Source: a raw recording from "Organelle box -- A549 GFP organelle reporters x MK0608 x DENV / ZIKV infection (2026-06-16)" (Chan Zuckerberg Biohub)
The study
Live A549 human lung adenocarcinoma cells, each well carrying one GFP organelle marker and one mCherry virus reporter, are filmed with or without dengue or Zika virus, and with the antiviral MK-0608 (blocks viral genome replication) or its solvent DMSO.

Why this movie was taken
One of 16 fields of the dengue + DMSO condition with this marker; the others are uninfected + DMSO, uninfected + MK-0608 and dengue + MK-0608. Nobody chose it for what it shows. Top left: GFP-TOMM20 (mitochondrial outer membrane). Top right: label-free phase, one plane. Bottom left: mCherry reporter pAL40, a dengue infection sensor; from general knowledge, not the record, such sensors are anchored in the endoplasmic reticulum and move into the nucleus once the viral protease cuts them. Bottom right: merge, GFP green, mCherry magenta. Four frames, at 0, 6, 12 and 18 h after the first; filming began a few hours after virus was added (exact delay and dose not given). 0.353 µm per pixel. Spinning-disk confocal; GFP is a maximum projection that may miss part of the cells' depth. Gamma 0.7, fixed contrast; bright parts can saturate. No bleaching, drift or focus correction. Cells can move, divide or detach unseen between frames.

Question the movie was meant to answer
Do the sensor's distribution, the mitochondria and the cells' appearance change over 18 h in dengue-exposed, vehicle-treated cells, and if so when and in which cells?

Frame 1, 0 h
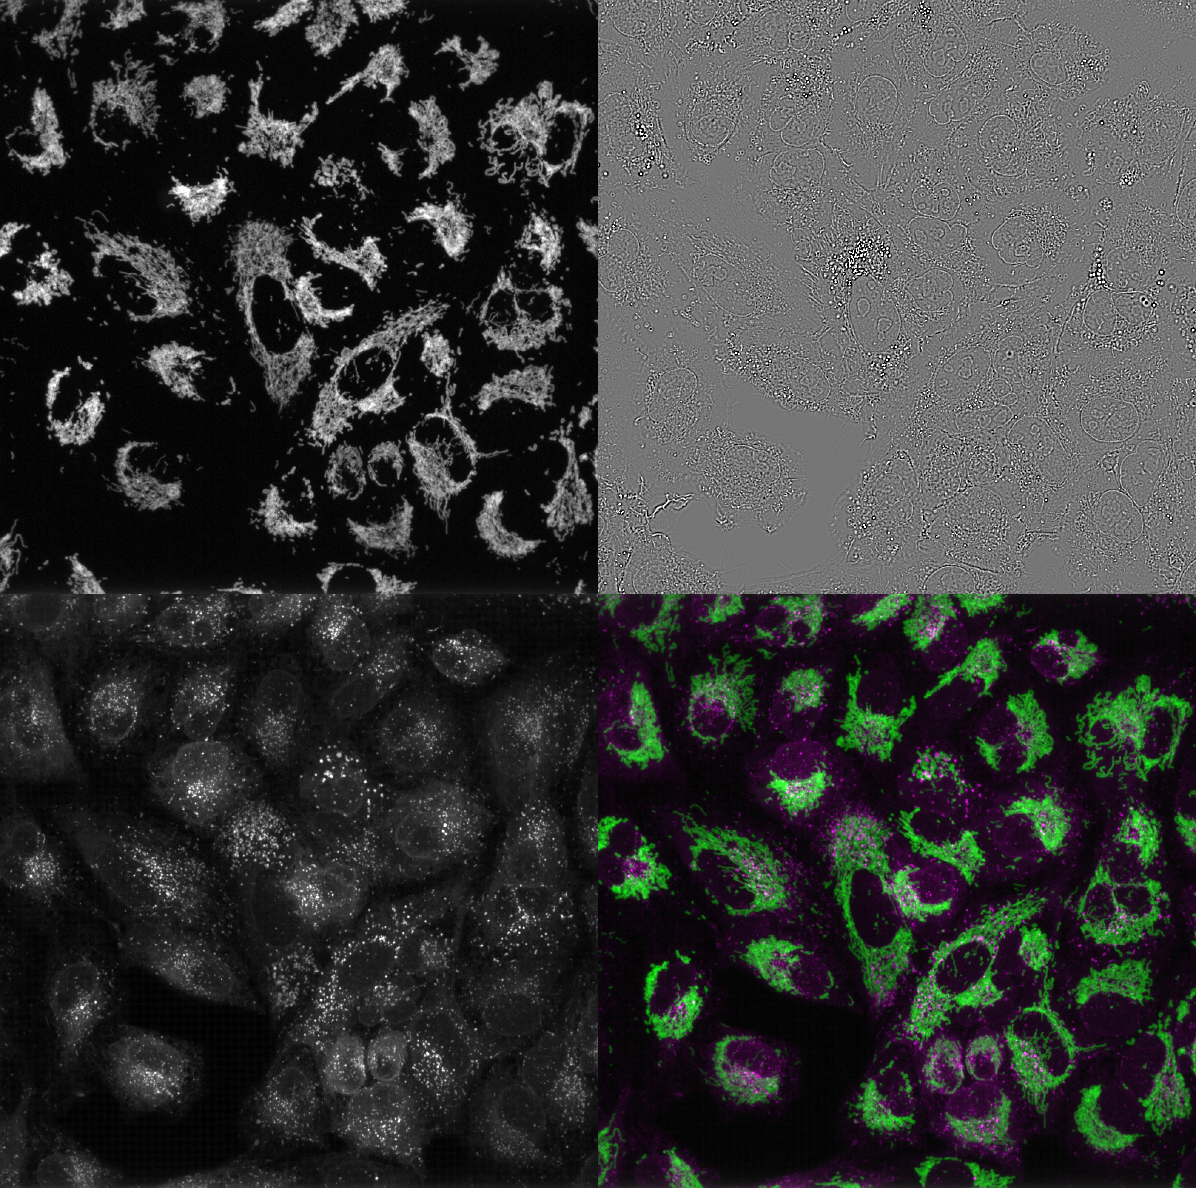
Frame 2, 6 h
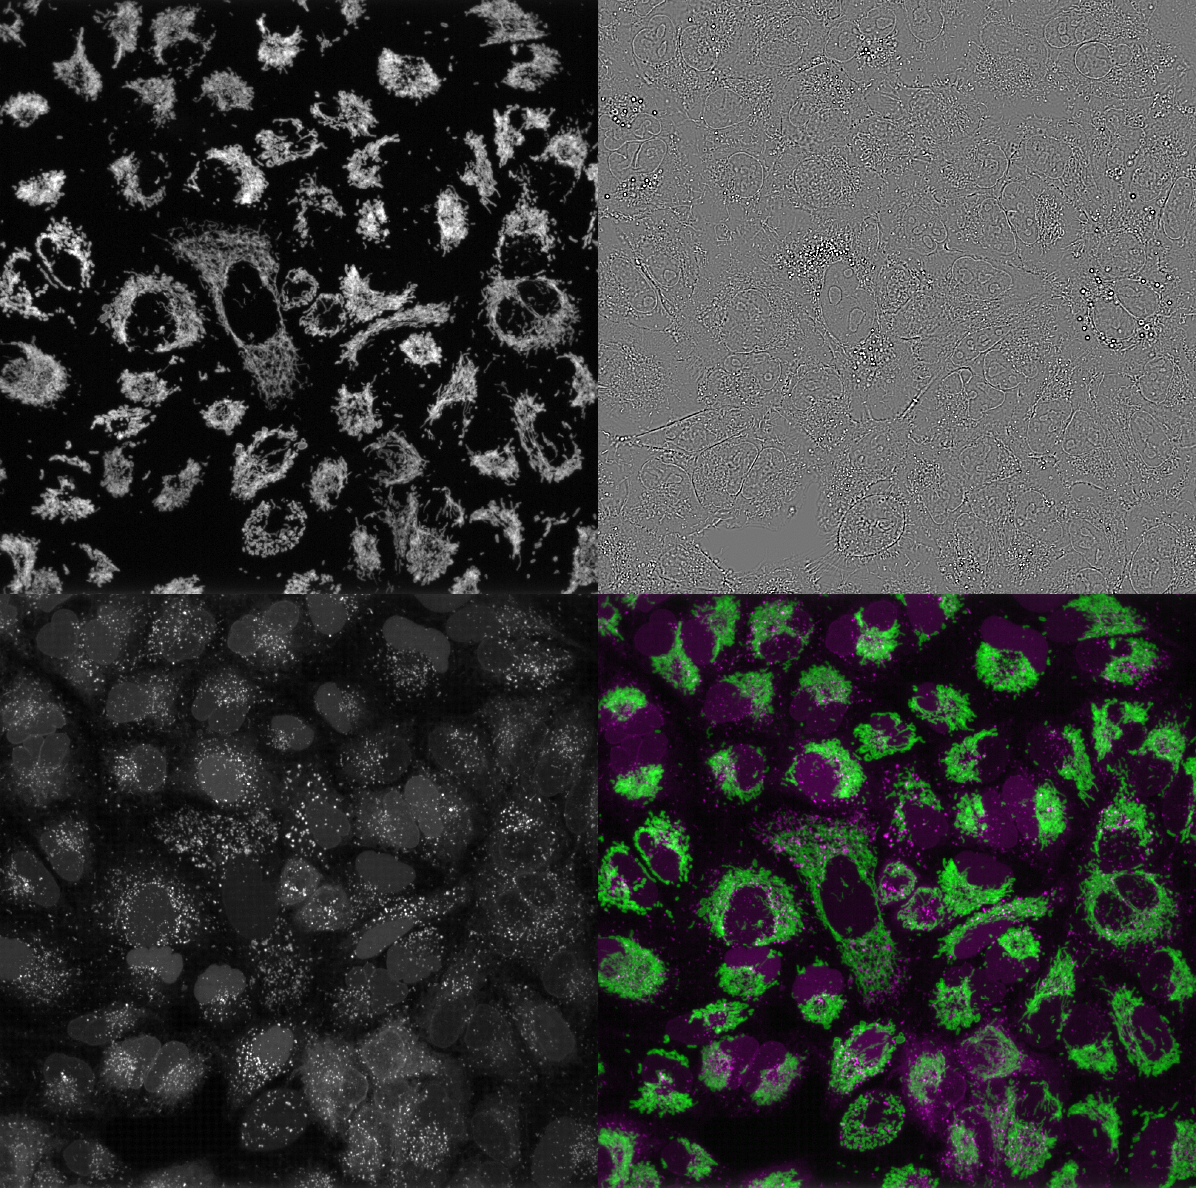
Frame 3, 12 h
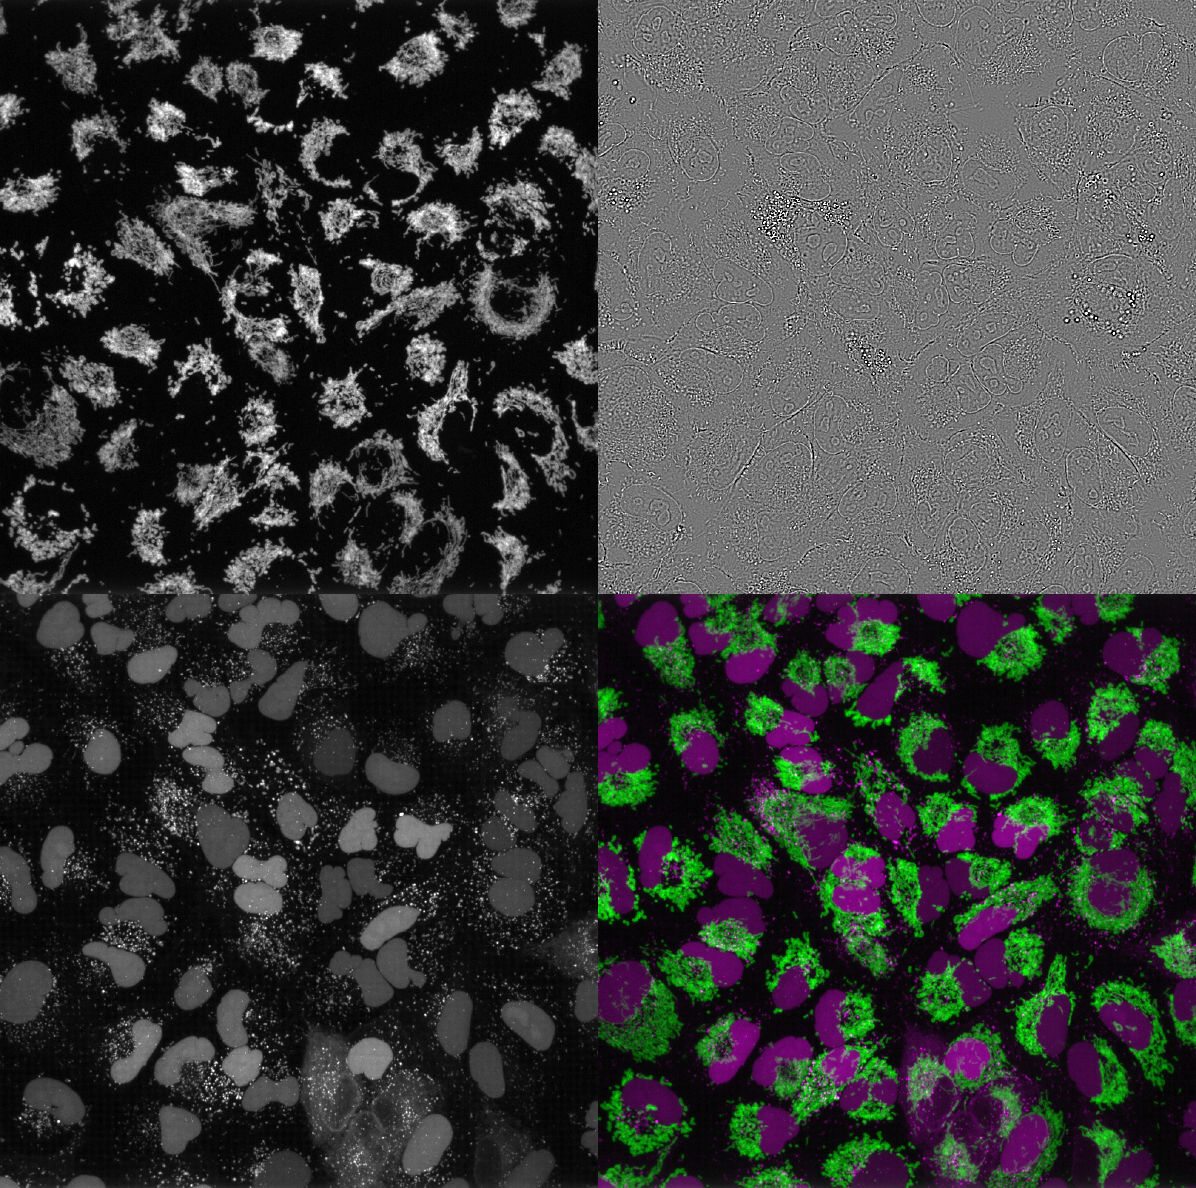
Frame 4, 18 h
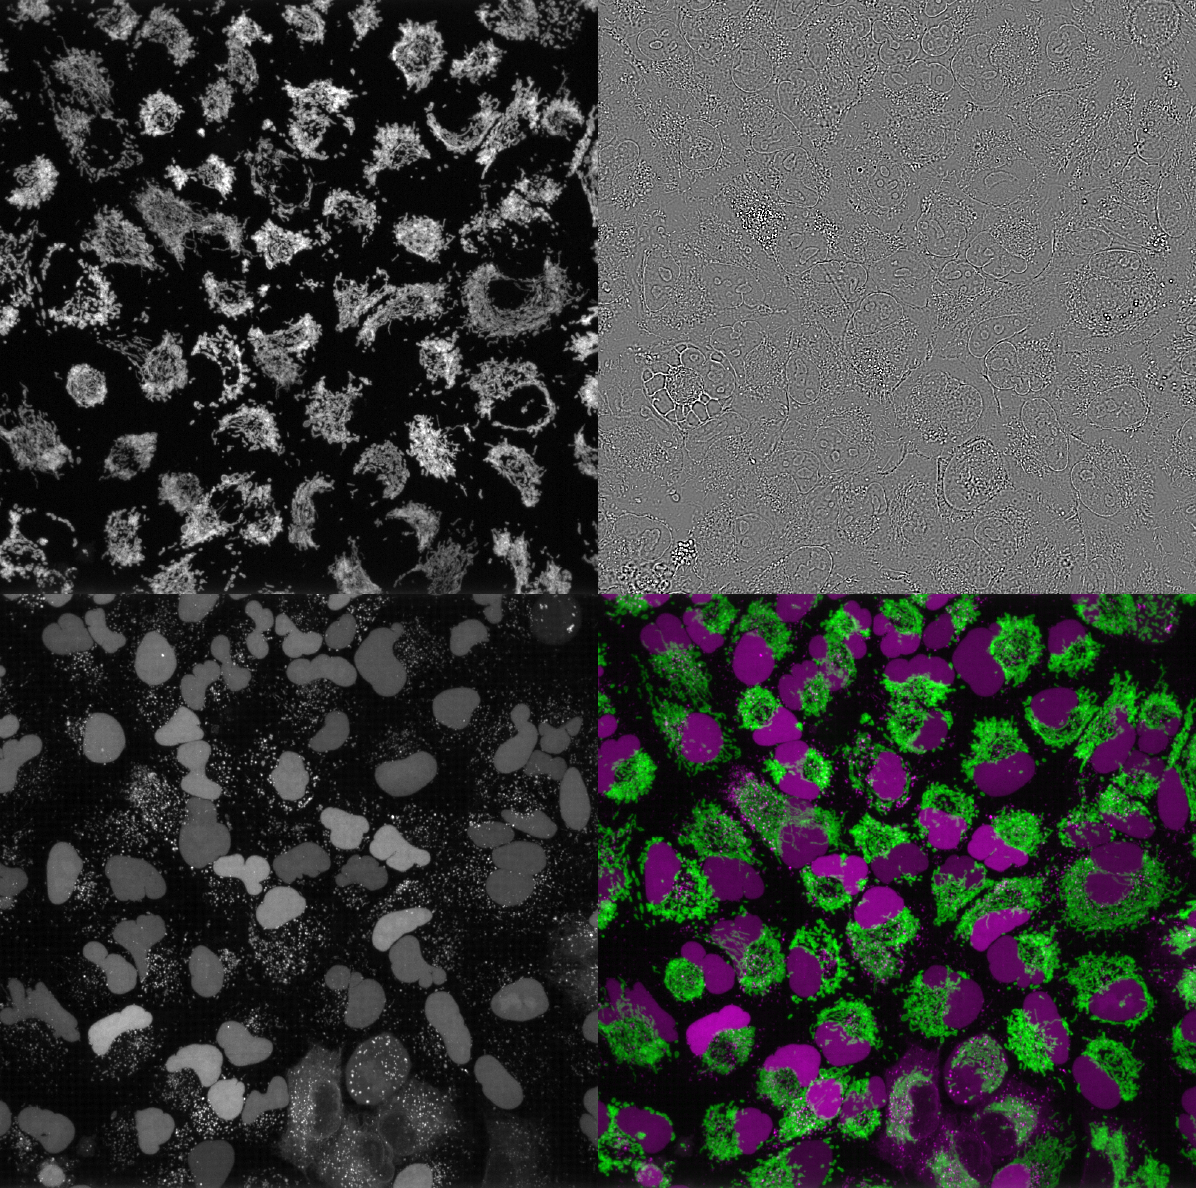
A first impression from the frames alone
Holdout cells appear to carry dimmer TOMM20-GFP and more sensor, in a region already distinct at 0 h. Mitochondria in and around the holdouts look fainter than most of the field, while the sensor haze is stronger. A small pair at nearly the same place at 0 h already has dim mitochondria in a sensor-rich area. Opposite shifts in two markers would fit a pre-existing subclone rather than a state caused by exposure, and could explain why resistance is shared by neighbours. Continuity from the 0 h pair is a guess because frames are 6 h apart.

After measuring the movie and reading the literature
Dengue-sensor holdouts lean dim; resistant type not shown
A small patch of lung cells that still lacked the dengue sensor signal at 18 hours sits where unusually sensor-rich, somewhat dim cells sat at the start, and such holdout cells lean towards dimmer mitochondria overall, but the link is weak and inconsistent and does not show a resistant cell type that existed beforehand.

What is missing comes first: lineage cannot be tracked across 6 h gaps, raw intensities are not available, and all dengue + DMSO fields come from one well. The test that could ask whether cells at 0 h foretell holdouts was null.

By 12-18 h nearly all cells in this field have sensor-filled nuclei, apart from a cluster at the lower edge and a few others. The first reader saw dim mitochondria and strong sensor haze there and proposed a pre-existing resistant subclone.

The observation is partly right. At 0 h three masses at that spot rank at the 93rd-100th percentile for sensor and at the 3rd, 37th and 14th for TOMM20-GFP. At 18 h three of three cluster holdouts are still extreme for sensor and at the 28th-31st percentile of positives for GFP. The other two holdouts in the field are not dim (98th, 76th). Shading is small and threads are sharp, but maximum projection mixes brightness with cell thickness and could contribute. High haze at 18 h is expected of any cell that has not cleaved its sensor.

Across three fields the result is mixed. Ten of 17 hand-checked holdouts lie in the bottom GFP third (5.7 expected, p = 0.027 if independent, which neighbours are not). Yet the within-field permutation gives p = 0.32 and the local comparison p = 0.24. A plain haze cut gives a significant lean to dim (p = 0.010-0.038), though it includes dividing and dying cells. C2_9 carries most of it; C2_13 and the drug field show no difference. So a weak association at 18 h is not excluded.

A pre-existing opposed-marker population is not seen. Low-GFP/high-sensor cells at 0 h are at chance: 7 of 61, 5 of 38 and 7 of 54, with 5 of 32 in the uninfected field. Marker correlations run from -0.35 to +0.33. Neighbourhoods of 17 later holdouts do not differ from those of 173 positives at 0 h (haze p = 0.17, GFP p = 0.25). In C2_13 a dim lower-right region ends with 7 cleared masses and 2 holdouts, and in the main cluster a dim ring encloses a bright filled nucleus at 12 h. That these cells are relatives is inferred.

I conclude that this is most likely ordinary transgene variation with one sensor-rich patch; sensor load delaying the readout is a live rival. Inherited A549 states that set susceptibility are published for adenovirus (PMC11542551), and heterogeneous dengue load for Huh7 (PMC5826272). Only the marker link would be new, and it is not established.

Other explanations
1. Pre-existing low-GFP/high-sensor resistant subclone (first reader), about 12%.
For: 3 cluster precursors at 0 h; 10 of 17 holdouts dim at 18 h; C2_9 holdout region sensor-rich at 0 h (0.80 versus 0.47).
Against: chance number of such cells at 0 h; null pooled 0 h test; C2_13 eye-traced precursors not sensor-rich (p 0.94); a bright filled nucleus inside a dim ring in the cluster at 12 h.

2. High sensor load delays or masks the readout, about 15%.
For: sensor-rich precursors in main and C2_9 (eye-traced p 0.005 and 0.047, but the main ones were chosen because they stood out); 6 h position test p 0.0006, partly circular since cleavage has begun.
Against: some very sensor-rich cells fill brightly in C2_9.

3. Chance or late infection shared by neighbours, about 10%.
For: few holdouts, often adjacent. Against: extreme haze at the cluster's spot at 0 h.

4. Infected cells look brighter or holdouts dimmer through shape and maximum projection, about 8% as sole cause. For: projection sums nothing but favours compact, thick cells; per-mass integrated GFP shows no bottom-third excess (6 of 17). Against: field medians of GFP hardly change over 18 h (0.301 to 0.297). It does not explain the 0 h sensor excess.

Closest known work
PMC11542551 (opened at passages), nearest: in A549 cells, fluctuation analysis of clonal isolates shows pre-existing states, with memory over 9 weeks, giving high or low adenovirus infection. Same: cell line, inherited susceptibility. Differs: adenovirus; no organelle or sensor marker. Left as new here: only the untested idea that sensor or TOMM20 level marks such a state for dengue.

PMC9640912 (opened at passages): ER-anchored, protease-released dengue reporter; nuclear signal from about 8 h in U2OS. Same: sensor type. Differs: cell line; resistant clusters not analysed in the passages read.

PMC5826272 (opened at passages): single-cell RNA-seq of dengue and Zika in Huh7; extreme heterogeneity in virus abundance, and cause versus consequence left open. Differs: no imaging or lineage.

PMC5086603 (abstract only): A549 subclones differ in hepatitis E virus replication.

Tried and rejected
- GFP-haze correlation over all cells: mixed sign.
- Top-haze fifth versus rest at 0 h: GFP ratios 0.83-1.10, none significant; uninfected 0.89-1.01 over four times.
- Hand-checked holdouts, four GFP measures: permutation p 0.19-0.35.
- Haze-cut holdouts without hand checking: significant at 18 h (p 0.010-0.038); kept as evidence against my reading, but the class is contaminated.
- 6 h haze as predictor: p 0.0006, confounded by cleavage.
- Eye tracing 0-18 h: not blinded, 6 h gaps; a lead only.
- Shading, saturation: too small.
- Two C2_9 cells with partly filled nuclei (GFP 0.27, 0.22) were left out as ambiguous; including them would strengthen the dim lean.
- Not opened: D2_8, both B2 fields, A2_1 (limit of five).

